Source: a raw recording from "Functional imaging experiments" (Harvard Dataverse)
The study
Two-photon imaging of one mushroom body output neuron type (MBON03, MBON04 or MBON22) in 27 tethered flies, single- or group-housed, in five 5-min trials each: alone, before, during, and 1 h and 2 h after a second fly enters the arena.

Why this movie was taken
One recording of many, not chosen for what it shows and possibly uneventful. It is trial 2 of 5 ("before") of one adult female Drosophila, head-fixed on an air-supported ball; the second fly is in a waiting room, out of sight. Single housing is inferred from the label "iso". The fly's first, alone trial is the control. MBON03 (MBON-beta'2mp) neurites express GCaMP6s and tdTomato. Three panels show one field: top, green, GCaMP6s (calcium); middle, GCaMP6s dF/F, black (0 or less) to pale yellow (1.5 or more), F0 being each pixel's 20th percentile; bottom, magenta, tdTomato, a calcium-insensitive structural marker. Single plane, 0.311 µm/pixel, orientation unknown; 300 frames 1.00 s apart (0 to 300.6 s), each the mean of 8 raw frames, aligned on tdTomato and smoothed. Edges exposed by alignment are filled by reflection. Focal drift, deformation and bleaching are uncorrected, so changes shared with tdTomato may not be calcium. The authors excluded the first minute because of possible effects of laser onset. No timed stimulus; walking is not shown.

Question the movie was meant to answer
Does GCaMP6s signal in MBON03 neurites change over the trial, where and when, and is any change absent from tdTomato?

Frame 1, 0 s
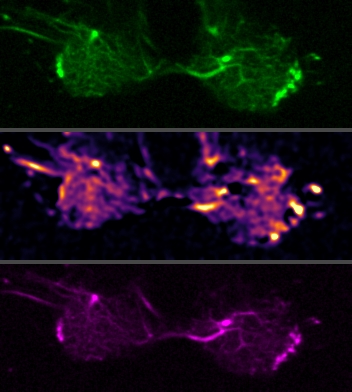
MBON03 is a mushroom body output neuron, known from other work to be glutamatergic, with one cell per hemisphere whose dendrites fill the contralateral β'2mp compartment of the medial lobe (PMC4273437). They collect cholinergic Kenyon cell input, which local dopamine neurons can modify. Its output reaches brain regions that bias approach or avoidance. Here the fly, probably housed alone, awaits a companion it cannot see, so the movie probes ongoing activity and any slow change in state, without a timed stimulus. GCaMP6s reports calcium entering through channels and receptors during depolarization.

The plane cuts two fine neurite meshworks, probably the arbors of the two hemispheres, joined by a thin neurite that likely crosses the midline. A thick process enters one arbor, and bright varicosities line both outer margins; this plane alone cannot separate dendrite from axon.

GCaMP6s stands about 70% above its quiet level throughout both meshworks, consistent with shared calcium elevation. The same fly's earlier alone trial also opens high, however, so laser onset or fresh, unbleached indicator could produce much of this offset. The hottest spots sit along the thick neurite and marginal varicosities, some beside dark gaps, suggesting that these structures lie slightly away from their usual positions rather than intense local calcium. tdTomato confirms the anatomy, but one frame cannot establish a change.

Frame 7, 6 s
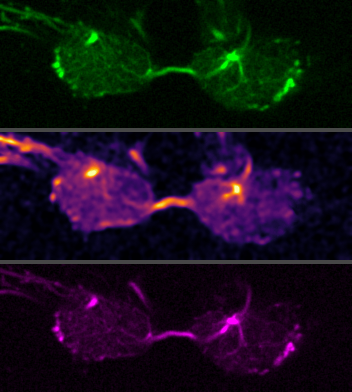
MBON03 shows its largest GCaMP6s signal at 1 s, after a further climb within the first second: from about 70% to 100% above the quiet level in both arbors, most strongly in the arbor entered by the bundle of fine processes. It then eases steadily, to about 75% by 5 s, while tdTomato shows nearly the same anatomy and changes by only a few percent. A shared change in Kenyon cell drive could produce this. The same fly's earlier alone trial opens with the same brief rise and fall, though, so a response to laser onset, or an effect of it on the indicator, is at least as likely as spontaneous activity.

Between 5 and 6 s the brain shifts in depth, probably because the fly moves. Both markers now reveal a stout neurite bridging the arbors, so its earlier thinness was a grazing cut, and a branch point with several neurites radiating from it. The hot bridge and branch point therefore partly reflect newly sampled neurites and cannot by themselves show calcium entry. The meshworks look dimmer and more even, and without the dark gaps this plane probably lies nearer the usual one. Whether calcium also fell cannot be separated from the shift.

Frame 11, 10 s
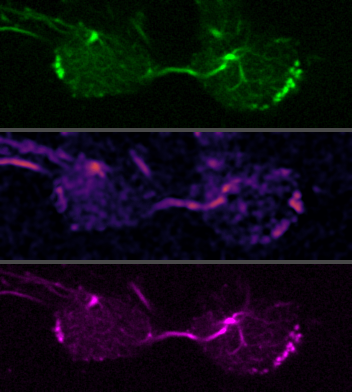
MBON03 probably lets its calcium fall between 6 and 9 s. GCaMP6s fades by more than half through both meshworks, from about 60% to 25% above the quiet level, while tdTomato keeps nearly the same anatomy and brightness, so this decline, unlike the drop at 5 to 6 s, is hard to blame on depth. Both arbors fade together, as expected if shared Kenyon cell drive or a response to laser onset wanes and pumps and exchangers clear calcium; the slow unbinding of GCaMP6s would stretch the decay over seconds. Faster early bleaching of GCaMP6s than tdTomato remains an alternative. The bridge loses about half of its excess GCaMP6s in the same three seconds, more than its tdTomato changes, so it probably shares the calcium fall. The branch point stays hot as its tdTomato strengthens, which fits a structural offset.

Between 9 and 10 s the brain shifts again: both markers show the bridging neurite running continuously into the branch point, a neighbouring ascending process fading, and more marginal varicosities appearing. The weaker hot spots suggest this plane is nearer the usual one, correcting my placement of the 6 s plane. The cooling at this step is therefore not clearly a further calcium fall.

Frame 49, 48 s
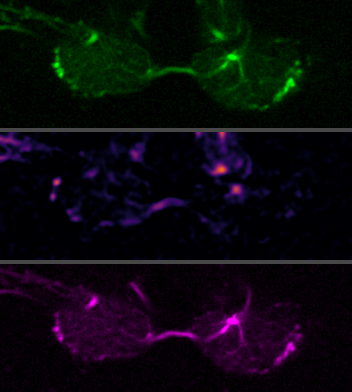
MBON03 settles toward its low calcium level but keeps producing small rises. GCaMP6s lifts briefly at 17 s, falls to near baseline in both meshworks by 23 s, lifts weakly at 26 to 27 s and is low again from 29 to 35 s, while tdTomato dims only slowly. The brain repeatedly returns to similar depths, so matched views can be compared: the meshwork is dimmer at 23 and 35 s than at 10 s, and at 29 and 48 s than at 16 s. That favours waning drive or clearance over depth alone for the overall decline, though early bleaching may add to it.

From about 38 to 45 s both meshworks stay raised, by some 25 to 30% in the arbor entered by the fine bundle and half that in the other, and are low again by 48 s. tdTomato shows no comparable rise, and bleaching cannot produce one, so a sustained weak input common to both arbors is the best reading. The same arbor leads at 17 and 26 s.

The bridge, branch point and marginal varicosities heat and cool as their tdTomato outlines shift, so much of their signal is structural. Because similar depths recur, my single "usual plane" was too simple. The hot spot above the branch point at 48 s has almost no tdTomato and cannot be checked this way.

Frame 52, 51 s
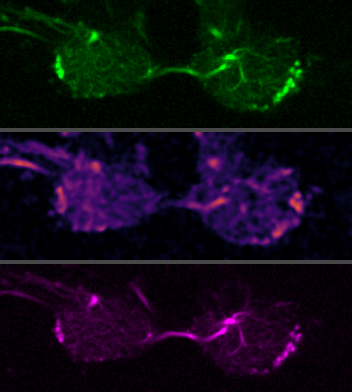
MBON03 probably raises its calcium again, this time clearly across both arbors. GCaMP6s is low in the meshworks at 48 and 49 s, begins to rise at 50 s and is much higher by 51 s, most strongly in the arbor entered by the fine bundle. tdTomato in the same meshworks does not brighten, and bleaching cannot produce an increase, so calcium entry is the best explanation. The near-synchronous rise suggests renewed input common to both arbors, perhaps from Kenyon cells, and makes the similar 42 s rebound more credible. The low level was therefore not a settled endpoint.

The brain also shifts in depth from 49 to 51 s: in tdTomato the process ascending from the branch point fades and a lateral branch appears. Fly movement could accompany both events, but walking is not shown. Heating along the neurite beside the bridge, the bundle and the marginal varicosities thus mixes calcium with resampling. The spot above the branch point cools while the arbor brightens, so it probably reflects depth.

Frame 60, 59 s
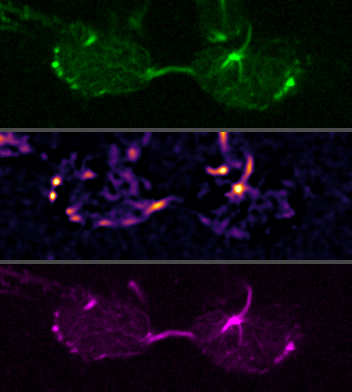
MBON03 lets its calcium transient run down over about nine seconds. GCaMP6s peaks at 52 s, about 50% above the quiet level in the arbor entered by the fine bundle and 40% in the other, then fades through 54, 55 and 56 s to roughly half or less, while tdTomato keeps nearly the same anatomy and brightness until 55 s. This roughly matched plane makes a real fall in calcium the best reading. Input common to both arbors probably lapsed, letting pumps and exchangers clear calcium, with slow GCaMP6s unbinding stretching the decay. A rise followed by such a fall is not the one-way decline expected from bleaching. The arbor entered by the fine bundle remains about twice as raised as the other at 56 s, perhaps because its drive or clearance differs, but the plane has begun to shift.

By 58 to 59 s the brain has clearly moved in depth: tdTomato again shows the process ascending from the branch point and regrouped marginal varicosities. Their intense dF/F, and that of the bridge's end, is therefore mainly structural, set among meshwork that is dim but not yet at rest. The spot above the branch point also returns with this depth, supporting a non-calcium origin.

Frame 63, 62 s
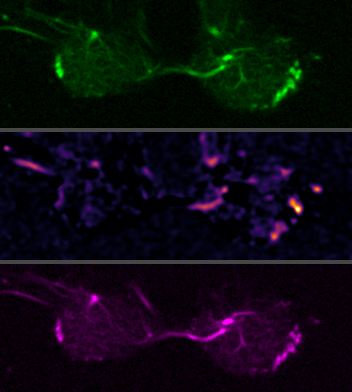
MBON03 lets the last of the transient drain away, with no convincing new entry in either arbor. GCaMP6s in both meshworks falls by about half from 59 to 60 s and is near baseline at 61 s. tdTomato shows almost the same view at 59 and 60 s and dims by only a few percent, so a continuing fall in calcium is the best reading. Shared input is probably weak now, with pumps and exchangers bringing calcium back to rest about ten seconds after the rise began. Nearly all of the transient fell within the first minute, which the authors excluded.

The brain moves in depth at 61 s and further at 62 s, perhaps as the fly moves. tdTomato loses the process ascending from the branch point and reveals the bridge entering the arbor, a lateral branch and more varicosities, so their dF/F is mainly structural. Faint meshwork patches at 62 s arrive with this shift and cannot be called calcium entry. The spot above the branch point still has almost no tdTomato counterpart; it may be autofluorescence or another structure rather than MBON03.

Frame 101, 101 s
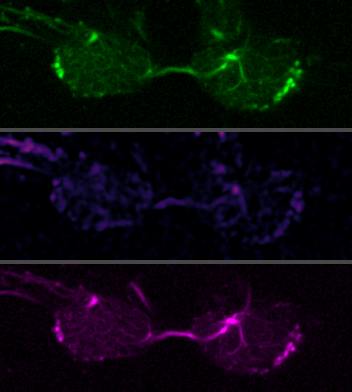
MBON03 makes two weak calcium rises shared by both arbors, then stays low on average. The first runs from about 66 to 72 s, with GCaMP6s some 20% above the quiet level through both meshworks and the bridge, while tdTomato shows no matching brightening. It fades to near baseline by 75 s and to the lowest level so far at 78 s. The second begins by 81 s, dips, reaches about the same height at 85 s and is gone by 88 s. Such even elevations suggest weak input common to both arbors. They are smaller than the 51 s transient and not concentrated in the arbor entered by the fine bundle, so that earlier bias is not fixed.

The brain moves repeatedly in depth throughout, perhaps with fly movement. At 75 and 87 s tdTomato reveals the process ascending from the branch point, and the same neurites heat both times among dark meshwork, marking a recurring view rather than repeated calcium entry. In matched views the meshwork is clearly brighter at 81 than at 95 s, which supports the second rise. A fainter lift passes at 97 s, and by 101 s only patchy signal remains, consistent with weak drive and near-resting calcium.

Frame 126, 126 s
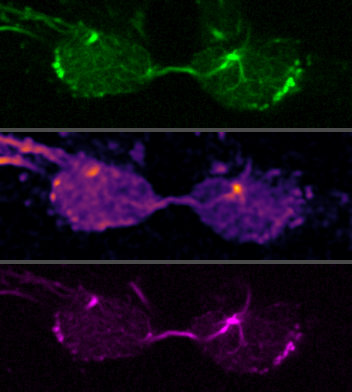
MBON03 produces a modest calcium rise and then a much larger, abrupt one, both across both arbors. GCaMP6s climbs from 104 s to a peak at 107 s, about 35% above the quiet level in the arbor entered by the fine bundle and 27% in the other, then wanes unevenly and is at rest by 118 s. Views at 102, 107 and 118 s are nearly identical in tdTomato, so calcium entry and clearance are the best reading.

The meshworks stay nearly dark to 122 s and lift faintly from 124 s. Between 125 and 126 s both brighten sharply, to about 67 and 49% above the quiet level, the largest rise since the opening seconds and strongest in the arbor entered by the fine bundle. tdTomato shows closely similar anatomy at 118 and 126 s and is only about 7% brighter at the last, so neither depth nor bleaching readily explains the rise.

Renewed input common to both arbors, perhaps from Kenyon cells, would fit, and both rises fall outside the excluded first minute. The fine bundle brightens far more than its tdTomato, so calcium also rises in these neurites. The bridge is about as hot at 109 s, during the earlier rise; the branch point probably combines calcium with slight resampling. The spot above it is hottest when the meshworks are dark and weaker at 126 s, so it does not simply follow MBON03 calcium.

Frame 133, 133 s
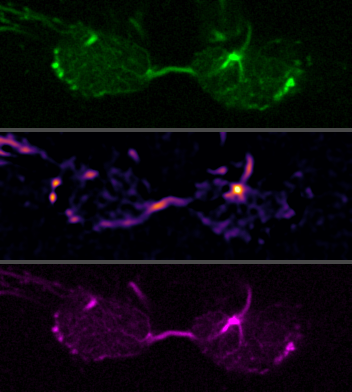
MBON03 ends this calcium rise within about seven seconds, slightly faster than the 51 s transient. GCaMP6s drops steeply through both meshworks from 126 to 128 s, losing more than a third of its height, ticks up again at 129 s in the arbor entered by the fine bundle, then roughly halves there by 131 s and is nearly gone by 133 s. Between 126 and 131 s tdTomato shows similar anatomy and meshwork brightness, so falling calcium is the best reading. Drive common to both arbors has probably lapsed, letting extrusion outpace entry; the uneven decay suggests input waned irregularly, although small depth shifts from 127 to 129 s could also contribute.

The fine bundle loses most of its excess GCaMP6s along with the meshwork, supporting a calcium signal in these neurites too. By 133 s the brain has moved in depth: tdTomato strengthens the process ascending from the branch point and regroups the marginal varicosities, yet still shows the meshwork. The neurites that heat against dark meshwork, including the bridge and branch point, therefore mark resampling.

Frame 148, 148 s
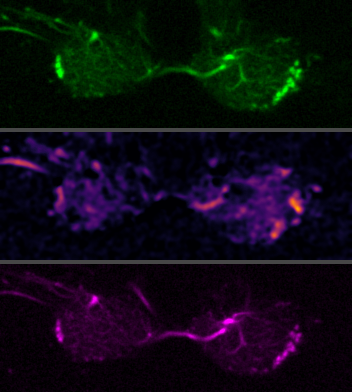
MBON03 lets the last of its calcium drain away and then raises it again across both arbors. GCaMP6s is faint in the meshworks at 133 and 135 s, lower at 138 s and nearly absent from 141 to 145 s, then begins to lift at 147 s and is diffusely high by 148 s. tdTomato shows closely matching anatomy at 145 and 148 s, with a meshwork only a few percent brighter, so calcium entry is the best reading. Renewed drive common to both arbors could explain it. The rise is at least as strong in the arbor containing the branch point, so the other arbor's advantage at 126 s is not fixed.

The brain swings back and forth in depth, with an extreme excursion at 142 to 144 s, but similar views recur and allow comparison. The bridge and branch point cool from 133 through 138 to 141 s toward one side of this range; the bridge's end, marginal varicosities and a bundle process cool from 135 to 145 s, then reheat at 148 s, toward the other. The bridge's tdTomato changes little, so my 133 s reading was too purely structural: these neurites probably carry calcium signals on top of a depth-dependent offset.

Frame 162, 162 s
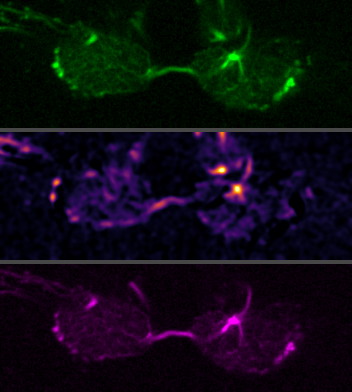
MBON03 lets this calcium rise fall partway and then revives it at least twice, probably because shared input returns before extrusion finishes. GCaMP6s peaks at 149 s, about 40% above the quiet level in both arbors, drops by about half by 151 s, and recovers somewhat at 153 to 155 s, most in the arbor containing the branch point. It is low in the fine-bundle arbor by 157 s, when tdTomato shows similar anatomy and meshwork brightness to 153 s and the bridge has cooled too, so a real fall in calcium is the best reading there.

The arbor containing the branch point then brightens again at 158 to 161 s, in a view close to that at 157 s, and the fine-bundle arbor follows at 161 to 162 s. This is better explained by a weak second entry than by resampling alone, though the lag between arbors could reflect tilt of the brain.

The bridge's end and marginal varicosities are at least as hot at 155 as at 148 s although the meshwork is dimmer, so their reheating, which I partly credited to calcium at 148 s, is weaker evidence than I suggested. By 160 to 162 s the brain moves in depth: tdTomato strengthens the process ascending from the branch point and regroups the marginal varicosities. The hot branch point and the spot above it are therefore mainly structural offsets.

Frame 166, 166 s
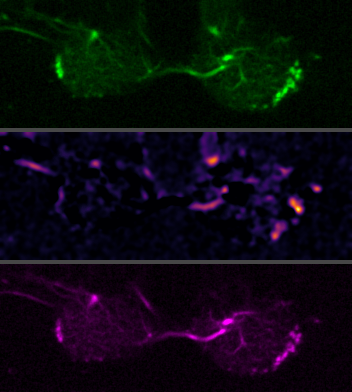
MBON03 lets a weak calcium rise lapse in both arbors. Meshwork GCaMP6s eases from 162 to 163 s while tdTomato stays almost unchanged and the bridge and branch point stay hot. This makes weak calcium entry a better explanation for the 162 s patches than resampling alone, and suggests that extrusion overtakes a small residual input. The offset of the bridge and branch point from the fading meshwork again looks mainly structural.

By 164 s both meshworks are near baseline, but the branch point and the spot above it cool too. Because that spot follows MBON03 calcium only loosely and strongly follows depth, a small depth change probably contributes.

The brain clearly shifts at 165 to 166 s: tdTomato loses the process ascending from the branch point, then reveals the bridge's end, a lateral branch and more marginal varicosities. Heating there therefore mainly marks resampling, and the meshworks stay near baseline.

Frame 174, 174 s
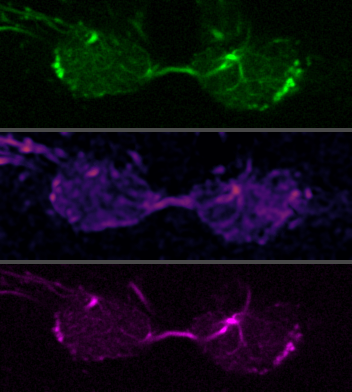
MBON03 raises its calcium again across both arbors, after its quietest moment of this interval. GCaMP6s in the meshworks is low from 166 to 169 s and at rest at 170 s, although tdTomato still shows the tissue. By 172 s it is about 20% above the quiet level in both, in a view closely matching 170 s and with tdTomato only 2 to 3% brighter, and it reaches 30 to 35% by 174 s, more even and continuous with the bridge and fine bundle. The rise also holds at another depth, where the meshworks at 173 s exceed those at 166 s. Calcium entry is therefore the best reading, probably from renewed drive common to both arbors, with neither clearly favoured.

The brain makes a large depth excursion at 171 s, so the patchy heating in the arbor containing the branch point then, while the other stays dark, is mainly resampling; the onset can only be placed between 170 and 172 s. Fly movement might accompany the rise, as at 51 s, but walking is not shown. The hot fork above the branch point at 171 s is a different structure from the spot seen there before, which has left the plane; that spot is weak at 174 s while the arbors are bright.

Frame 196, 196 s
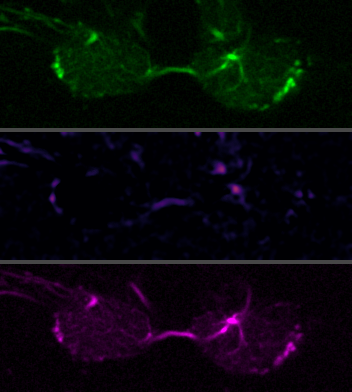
MBON03 holds this calcium rise for about four seconds, drops it abruptly, and then reaches one of its quietest states. GCaMP6s stays 25 to 35% above the quiet level in both meshworks from 174 to 177 s, roughly halves by 178 s, and has almost left the fine-bundle arbor by 183 s. In the arbor containing the branch point it lingers, still visible at 185 to 187 s. By 196 s both are nearly dark, although tdTomato shows almost the same anatomy as at 174 s and has dimmed only about 7%, against a GCaMP6s loss of more than a quarter. Falling calcium is therefore the best reading, probably as shared drive wanes and extrusion prevails; the lingering side could reflect residual input or slight tilt of the brain.

The bridge and fine bundle are also weaker at 196 than at 174 s in this matched plane, strengthening the case that they carry calcium signals. The branch point instead heats at 181 s as the meshwork fades, so a structural offset contributes there.

At 189 and 192 s the brain has shifted in depth: tdTomato loses the ascending process and redraws the bridge's end, so patchy meshwork and varicosity signals cannot establish renewed calcium entry.

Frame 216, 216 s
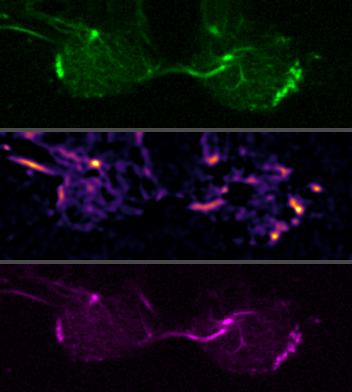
MBON03 keeps its calcium low for over fifteen seconds, then begins a modest rise, clearest in the arbor entered by the fine bundle. Both meshworks are nearly dark from 196 to 212 s, although tdTomato shows the tissue at various depths. Input is therefore probably weak, leaving calcium near rest. The bridge stays faintly warm at 203 and 206 s and cools at 209 s as the plane changes, so much of its residual signal is structural.

At 213 s GCaMP6s rises faintly through the fine-bundle arbor while the view is nearly unchanged from 209 s, and by 214 to 215 s, still at an intermediate depth, it is diffusely 20 to 30% above the quiet level there and 8 to 17% in the other arbor. tdTomato in the fine-bundle arbor brightens only about 3% from 213 to 214 s. Calcium entry is the best reading, perhaps from renewed Kenyon cell drive that favours one arbor.

By 216 s the brain has moved in depth: tdTomato loses the process ascending from the branch point and reveals a lateral branch and the bridge's end. Their intense dF/F, and that of the varicosities, is mainly resampling, and the meshwork, though still raised, turns patchy with dark gaps.

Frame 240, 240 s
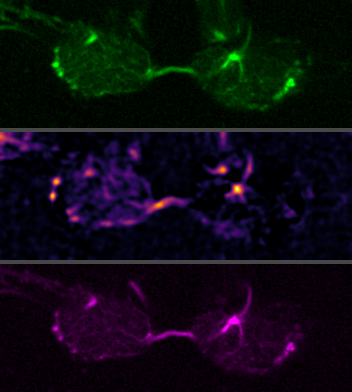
MBON03 sustains calcium in the arbor entered by the fine bundle and twice extends the rise to both arbors, about eight seconds apart. GCaMP6s at 220 s is about 27% above the quiet level in the fine-bundle arbor but half that in the other. It reaches 39 and 32% at 224 s, falls to near rest in both by 228 s and is high in both again by 232 s. tdTomato shows nearly the same view at 220, 224, 228, 232 and 236 s, so calcium entry and clearance are the best reading, although a depth excursion at 229 to 230 s hides the second onset. Intermittent shared input would fit.

After 232 s the arbors part. Both ease at 234 s, then the fine-bundle arbor recovers to about 35% by 237 s while the other keeps fading, to near rest by 239 s. Side-specific input is possible, but so is tilt of the brain.

In these matched views the bridge and fine bundle rise and fall with the meshworks, strong evidence that they carry calcium signals. The spot above the branch point does so only partly, staying bright as the meshwork fades at 226 s; out-of-focus neurites may contribute. By 240 s the brain has moved in depth and tdTomato strengthens the process ascending from the branch point, so heating there is largely structural, while calcium remains raised in the fine-bundle arbor.

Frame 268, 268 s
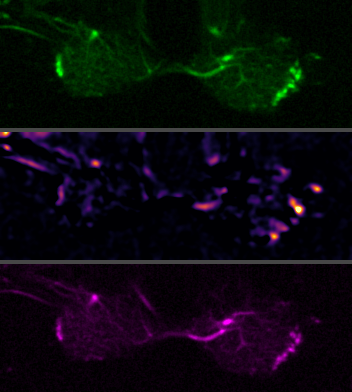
MBON03 makes two more calcium rises shared by both arbors, the second weaker, each followed by a return to near rest. GCaMP6s spreads evenly through both meshworks by 242 s and peaks at 243 s, about 39 and 32% above the quiet level, building on calcium already raised in the arbor entered by the fine bundle. The other arbor is back at rest by 247 to 249 s, whereas the fine-bundle arbor still holds about 17% and reaches rest only by 254 s. A second rise peaks at 256 to 257 s, at 20 to 25%, is waning at 259 s and is gone by 262 s. tdTomato shows similar anatomy and brightens by only a few percent, although small depth shifts could alter the apparent size of each rise. Intermittent common drive, perhaps from Kenyon cells, followed by calcium extrusion would explain this.

The views at 240, 254 and 263 s match closely, yet the fine-bundle meshwork and bridge are much stronger at 240 s, so calcium contributed there. The bridge's remaining warmth at 254 and 263 s, with that of the marginal varicosities and branch point, is probably depth offset.

By 268 s the brain has moved in depth: tdTomato reveals the lateral branch and regrouped varicosities, so their heating is mainly resampling while calcium stays low.

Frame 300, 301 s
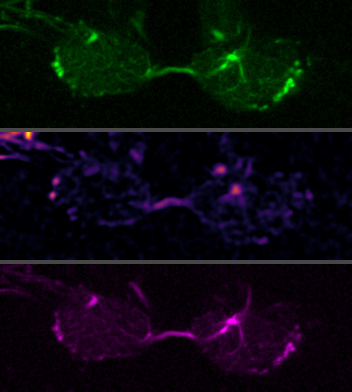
MBON03 ends the trial with three more calcium rises shared by both arbors. GCaMP6s is modestly raised from 269 to 273 s, drops to near rest at 275 s, and is raised again by 278 s, then near rest by 283 to 285 s in similar tdTomato anatomy. The views at 275 and 279 s match closely while the meshworks differ clearly, so these are two events about six seconds apart. From 293 s it rises again, first and more strongly in the arbor entered by the fine bundle, about 34% against 21% above the quiet level at 295 s, and evens out by 297 s. A depth shift exaggerates the bridge's end and varicosities then, but the whole meshwork is far brighter than in the closely matched view at 285 s.

The views at 273, 290 and 301 s also match: the meshworks are raised, nearly dark, then faint, so some calcium probably remains at the end. The branch point is hottest at 273 s yet still hot at 290 s, consistent with calcium added to a depth offset.

Over the trial, MBON03 probably received intermittent input common to both arbors, with extrusion restoring low calcium between rises. In tdTomato the meshwork moves only about an eighth as much, and the rises continue beyond the first minute, but nothing here links them to walking or the unseen fly.

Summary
MBON03 collects Kenyon cell input through its dendrites, and depolarization admits calcium that GCaMP6s reports. Here it probably received intermittent input common to both arbors, with pumps and exchangers restoring low calcium between rises. The highest signal, at 1 s, fell to near rest by 23 s; the same fly's earlier alone trial opens in the same way, so laser onset or indicator bleaching probably contributes. Weak rises followed at 17, 26 and 38 to 45 s, then a clear one peaked at 52 s and ended by 61 s. Weak rises at 68 and 85 s and a modest one at 107 s preceded the largest after the opening, at 126 s, when the meshworks rose to about 67 and 49% above their quiet level. Calcium rose again at 149 s, with revivals at 154 and 159 to 162 s, and at 174 to 177 s, before a quiet period from 196 to 212 s. It then climbed in one arbor from 213 s, with shared peaks at 224, 232 and 243 s, and further rises at 256, 272, 278 and 295 s. The brain repeatedly moved in depth, so the branch point and marginal varicosities often heated because the plane resampled them.

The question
Yes. GCaMP6s changes repeatedly in the meshworks of both arbors, usually by 20 to 40% and at most about 60% after the opening seconds. After 25 s, depth and slow trend together explain only about 15% of this variation. tdTomato in the same meshworks moves in the same direction but only about an eighth as much, which could be bleed-through or residual focus. The best evidence comes from matched views: 102, 107 and 118 s; 118 and 126 s; 145 and 148 s; 170 and 172 s; and 224, 228 and 232 s, when the bridge and fine bundle rose and fell too. Bleaching cannot explain these rises. Varicosities, branch point and bridge also follow the meshworks once depth is allowed for, but depth accounts for more than half of their signal, so no single hot spot there is proof of calcium. The opening decline and any link to behaviour are unresolved. Similar shared rises occur in the fly's alone trial, so they need not concern the unseen fly.

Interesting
1. Both arbors rise nearly together without a timed stimulus: their depth-corrected signals correlate at 0.83, with no lag at one-second resolution. Common Kenyon cell or dopaminergic drive could do this, or release from the GABAergic output neuron MBON11, which synapses on MBON03 dendrites (PMC7909955); spread through the bridging neurite is another possibility. I am confident of the synchrony, not its cause. Fast two-hemisphere imaging, single-cell labelling and unilateral silencing would test it.

2. The arbors sometimes part for several seconds: the fine-bundle arbor stays high at 213 to 220 and 236 to 253 s while the other is low, and the reverse holds at 158 to 160 and 182 to 186 s. This persists after correction for depth. Side-specific input, perhaps tied to turning, might bias one arbor; tilt of the brain is a serious alternative, so confidence is moderate at best. Volumetric GCaMP6s/tdTomato ratios with ball tracking would separate these.

3. The brain moves back and forth through a continuous range of depths, and large shifts fall near the 51, 174 and 230 s rises. After the first minute, however, the size of a depth shift from one second to the next does not predict calcium level or its change (correlations near zero), and calcium fell at 226 to 228 s without a large shift. If fly movement drives the shifts, it is not simply what drives the calcium. Synchronized body video and a calcium-insensitive control would test it.

